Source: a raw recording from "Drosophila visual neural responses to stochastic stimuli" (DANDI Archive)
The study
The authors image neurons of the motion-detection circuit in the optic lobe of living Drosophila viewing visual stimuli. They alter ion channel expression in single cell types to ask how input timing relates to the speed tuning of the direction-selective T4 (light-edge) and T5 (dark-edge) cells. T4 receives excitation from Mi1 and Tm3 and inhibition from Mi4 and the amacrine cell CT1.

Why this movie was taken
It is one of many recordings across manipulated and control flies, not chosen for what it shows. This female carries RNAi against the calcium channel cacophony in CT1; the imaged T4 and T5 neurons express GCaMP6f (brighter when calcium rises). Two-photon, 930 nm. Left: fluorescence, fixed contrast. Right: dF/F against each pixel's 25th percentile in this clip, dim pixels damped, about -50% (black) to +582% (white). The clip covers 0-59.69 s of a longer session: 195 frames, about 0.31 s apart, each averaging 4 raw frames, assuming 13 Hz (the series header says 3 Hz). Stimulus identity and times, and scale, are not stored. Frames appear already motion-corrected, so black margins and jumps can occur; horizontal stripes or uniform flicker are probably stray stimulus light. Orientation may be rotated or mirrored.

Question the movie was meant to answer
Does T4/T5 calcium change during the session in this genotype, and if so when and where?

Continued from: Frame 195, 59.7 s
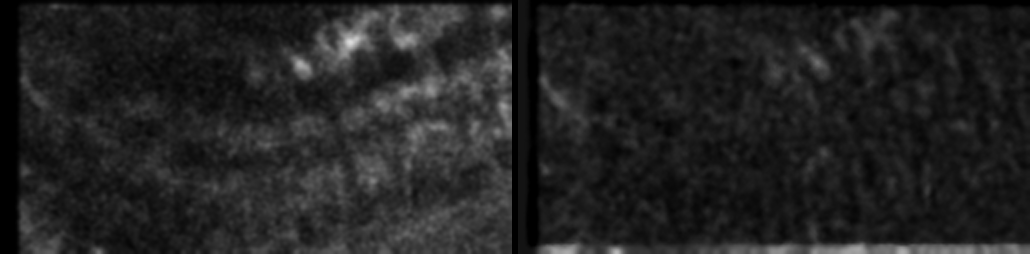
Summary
T4 and T5 cells compare inputs from neighbouring points in space, so motion in the preferred direction raises their calcium. CT1 normally adds inhibition; cacophony knockdown should weaken or retime it. Here the neurites are mostly at rest until about 11 s, apart from a weak spot near 10 s, then respond in brief, local bouts, never as whole layers. From 11.7 to 12.9 s, activity steps inward from the outer end of the layers in an upper and a lower group, then stalls and declines by 13.8 s. An edge exciting successive retinotopic columns would explain this. The same region responds repeatedly until about 25 s, while a patch at the upper tissue edge is bright mainly in the gaps, and the layers rest by 28.0–29.2 s. A second series starts at 33.2 s: activity steps outward at 34.5–35.7 s in the middle and upper levels, returns farther inward at 36.9 s, and strongly drives an upper-band group and a descending process at 38.2 s. Scattered bouts follow, with a strong local one from 52.6 to 54.2 s and a modest last one at 58.2–59.4 s. At 59.7 s most neurites are near rest.

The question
The movie answers this partly. T4/T5 calcium clearly changes in this genotype: dF/F is low at 0.0 s, high in separate upper and lower neurites at 12.9 s, high at other sites at 34.5 s and 38.2 s, and low again at 59.7 s. These rises are large and local, and similar brain shifts during quiet periods do not produce them, so movement cannot explain the main ones, though it may explain many faint fibres. Most activity lies toward the outer end and the near end of the upper band; the far bands respond rarely. In clips from two other flies with this knockdown and two controls, activity also rises near 12, 24, 34–35, 46–47 and 58 s. A shared stimulus sequence probably sets these times. Because stimulus times are missing and the imaged fields differ, speed tuning and the effect of CT1 knockdown remain unknown.

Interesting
1. Activity steps inward near 12 s, mainly in lower and upper levels, but outward near 35 s, mainly in middle and upper levels. The levels may be lobula plate layers holding cells tuned to different directions. Moderately unsure: each sweep spans few frames. Test with edges moving in known directions and layer-specific T4/T5 subtype drivers.

2. The upper-edge patch alternates with the lower clump (bright at 14.5, 16.0, 19.1, 22.2, 42.2 and 46.2 s, when the clump is weak). Cells tuned to opposite directions or contrasts would do this. Moderate confidence: slight movement often accompanies the patch, but similar shifts in quiet periods leave it dark. Test by imaging a wider field with known stimulus directions.

3. The upper knob often outlasts the lower clump (13.8, 24.0, 41.5 s), but not at 37.5 s, and the clump outlasts it at 44.6 s. Fibres between levels may be axons or cell-body fibres crossing the layers [PMC6797552], so the two sites may be different cells with different inputs rather than compartments clearing calcium unequally. Low to moderate confidence. Test with sparse single-cell labelling and faster volumetric imaging.

4. Activity between the shared times, at 15–22 s and 39.5–45 s, is stronger here than in the four other clips, two of them from the same genotype. The imaged receptive fields or the fly's own state may differ, so this is not evidence for the knockdown. Quiet periods also occur in the controls, and dF/F hides absolute resting calcium. Test by matching fields across more flies with stimulus records and verified knockdown.

